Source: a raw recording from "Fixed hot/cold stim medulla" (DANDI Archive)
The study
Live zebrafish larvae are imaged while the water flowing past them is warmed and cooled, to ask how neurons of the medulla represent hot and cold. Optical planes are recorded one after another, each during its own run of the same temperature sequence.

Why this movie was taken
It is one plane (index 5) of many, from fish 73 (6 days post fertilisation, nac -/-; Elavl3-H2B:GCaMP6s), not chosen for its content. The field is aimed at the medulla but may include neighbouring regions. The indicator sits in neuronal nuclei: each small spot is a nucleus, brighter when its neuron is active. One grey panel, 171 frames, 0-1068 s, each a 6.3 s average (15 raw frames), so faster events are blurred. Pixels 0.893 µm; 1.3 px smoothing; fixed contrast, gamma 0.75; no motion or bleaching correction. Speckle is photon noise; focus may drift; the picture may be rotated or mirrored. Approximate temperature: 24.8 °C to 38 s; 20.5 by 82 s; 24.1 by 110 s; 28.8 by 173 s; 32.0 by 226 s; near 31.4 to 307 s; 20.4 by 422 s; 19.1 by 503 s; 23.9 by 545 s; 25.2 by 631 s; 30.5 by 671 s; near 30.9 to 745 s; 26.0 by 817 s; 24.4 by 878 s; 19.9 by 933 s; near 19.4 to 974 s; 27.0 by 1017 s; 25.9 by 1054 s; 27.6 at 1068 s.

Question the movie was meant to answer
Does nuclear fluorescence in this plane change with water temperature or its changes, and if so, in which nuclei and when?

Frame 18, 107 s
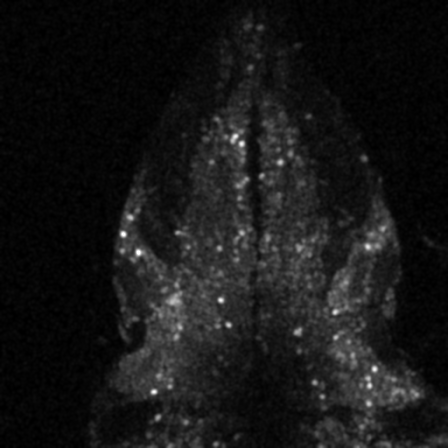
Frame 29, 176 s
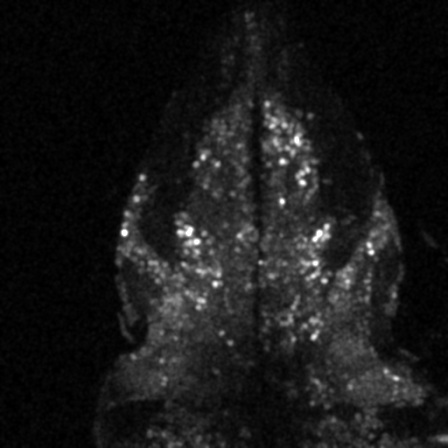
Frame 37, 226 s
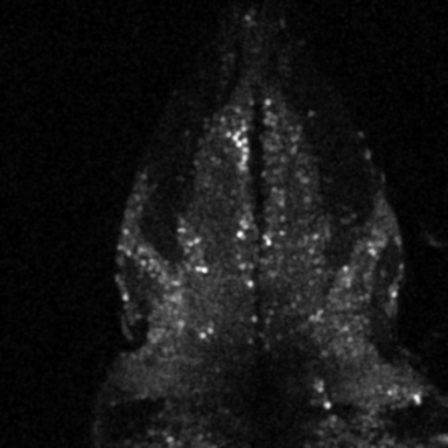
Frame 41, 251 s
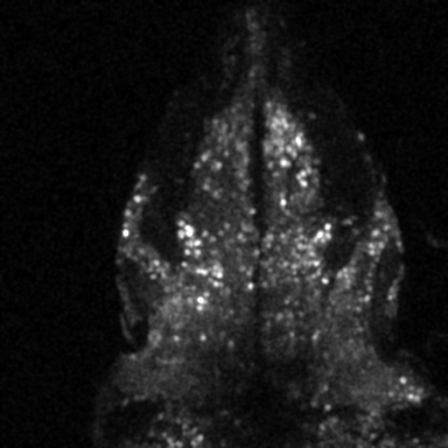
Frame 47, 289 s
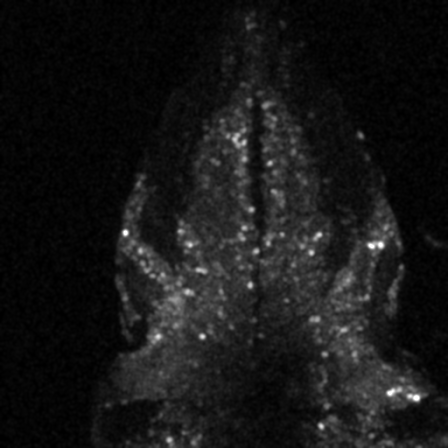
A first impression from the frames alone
One neuron stands out shortly after each of three rewarmings from cold. At 119, 547 and 1005 s a single vivid nucleus appears at nearly the same place in an otherwise quiet column. In all three cases water is returning through, or has just reached, about 24-25 °C after a cold period. The notes saw it at 547 s only and did not link the three. It is not vivid at 396 or 880 s, when water passes similar temperatures while cooling, so temperature level alone is a poor explanation. Inference: it may signal warming out of cold, or relief from cold. A nucleus at or beside this place also joins hot bursts (176, 251, 666, 691 s), and one is moderately bright at 25 s and late in the cold (974-980 s), so tuning may be broader or neighbours may be confused. Focus lagging water temperature could give the same hysteresis.

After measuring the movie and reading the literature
One brainstem neuron brightens in three rewarmings, not exclusively
One nerve cell in one young zebrafish's hindbrain became very bright in 3 of 3 rewarmings from cold and stayed dark in 2 of 3 coolings through the same temperatures, but it was equally active in the first cooling and at other times, and a match this good could arise by chance among the 536 cells searched.

The needed tests, worst first. Corrected for searching 536 nuclei, the alignment with rewarming is not significant (family-wise p 0.28 and 0.39). The same neuron was not found in adjacent plane 6. Depth was not measured and no calcium-independent label or tail record exists, so neither a depth change nor a movement cause can be tested directly.

What is seen is solid. One nucleus in the right-hand column sits within about a pixel of the same place in 3 of 3 rewarmings. It reaches 183-198 units over background against a quiet 14 ± 5.5. Nearby nuclei do not share this. Each frame averages 15 raw frames (6.3 s) of a single plane: this blurs fast events and could merge a short burst with a longer response, but it cannot by itself create a fixed spot over two to four frames. Clipping makes the peaks minimum values.

The meaning is narrower than first proposed. In cycles two and three the neuron gives 110 and 178 units while rising through 21.5-25.5 °C and 14 and 19 while falling. In cycle one it gives 111 and 102, so hysteresis holds in 2 of 3 cycles. It is bright from 13 s at a steady 24.8 °C and throughout the first cooling, and again in steady cold at 936 and 967-980 s. Of its 13 active episodes only 4 overlap a rewarming.

Its hot flashes fall in or beside frames when 10-18% of nuclei jump together, but it joins only 6 of 14 such frames and shows no significant side preference. They may be swim attempts; that is inference. The 540 s peak coincides with such a burst, although activity continues to 553 s.

Simple warming is not its trigger: it is silent outside bursts from 24.5 to 32 °C and from 25 to 30.5 °C. A cell in planes 10 and 11 does respond to many warming steps. In four of five other movies a few nuclei pass the strict rewarming test, only slightly above chance for each movie.

I favour episodic, state-dependent activity that overlaps rewarming. A recovery-from-cold cell, or one suppressed after heat, remains possible for this one cell only. The closest paper opened shows temperature-dependent slow activity in another zebrafish hindbrain region (PMC10171858); no source paper was found. Repeated rewarmings with tail recording and volumetric imaging would decide.

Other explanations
1. Genuine rewarming-from-cold or relief neuron plus other activity (about 18%). For: 3 of 3 rewarmings, silence in 2 of 3 coolings, single-cell shift p below 1/156. Against: first cooling 102, activity at 13-38 s with no earlier cold in the record, activity in steady cold at 936 and 967-980 s, family-wise p 0.28-0.39. 2. Simple warming-rate neuron (about 3%). Against: bout-free means 18-20 during the warmings 24.5-32 and 25-30.5 °C. By contrast a nucleus at matching places in planes 10 and 11 (r 0.52, same cell inferred) fires in many warming steps, although in plane 11 it also fires in steady cold from 949 s. 3. Absolute tuning near 24 °C (about 3%). Against: mean 19 during 560-631 s at 24-25 °C. 4. Focus or depth drift (about 5%). For: lateral shift follows temperature by several px, so depth may too; depth was not measured and no calcium-independent label exists. Against: neighbours do not follow; frames within about 0.5 px give 198 against 16-33 (frame 88); changes of over 100 units in 6 s. For frames 19 and 20, however, matched frames were often also bright (38-174), so that match does not discriminate. 5. Confused neighbours (about 1%): centroid constant; nearby spot at x 288 brightens mainly in bursts.

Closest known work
Nearest opened: PMC10171858 (opened). Larval zebrafish anterior hindbrain (ARTR) recorded at constant 18-33 °C; persistence and mean activity depend on temperature, with longer active periods when colder. Same: species, hindbrain, slow activity shaped by temperature. Differs: static temperatures, another region, no alignment to rewarming. PMC10624821 (opened): fly second-order neurons respond transiently to the onset of heating or cooling, largely independent of baseline temperature. Same: change coding. Differs: insect, about 1 °C/s, no selectivity for direction. PMC4843090 (opened): insect warm, cold and warm-cold projection neurons. PMC8996001 (opened in part): zebrafish imaging during gradual cooling as anaesthesia; no rewarming class in the passages read. PMC10770330 (opened): nematode cooling avoidance, no match for 'warming'. A zebrafish heat-circuit paper recalled from memory was not in the collection and is untested. What is left as new: one medullary cell, history-dependent in 2 of 3 cycles.

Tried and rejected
Clipping or display scaling: peaks clip but onset, fall and quiet levels do not. Mirror-side partner: three nuclei near the mirrored place, r -0.19 to -0.03. Same cell in plane 6: not found. Turn-direction cell: not supported. First score (weakest rewarming peak minus strongest cooling peak): target not in the top ten, because of the first cooling. Count of nuclei with rewarming index above 1: 33 against chance mean 21.7 and maximum 89, so no population-wide excess in this movie. Mere global activity: r -0.01 with the mean of other nuclei. Own-pattern similarity as focus proxy: r -0.10; similarity to plane 6: r -0.25, weak. Positive control: the strict test returns visible cells, including this one and plane 10 and 11 cells. Fish 76 gave none but drifts by almost 13 px.

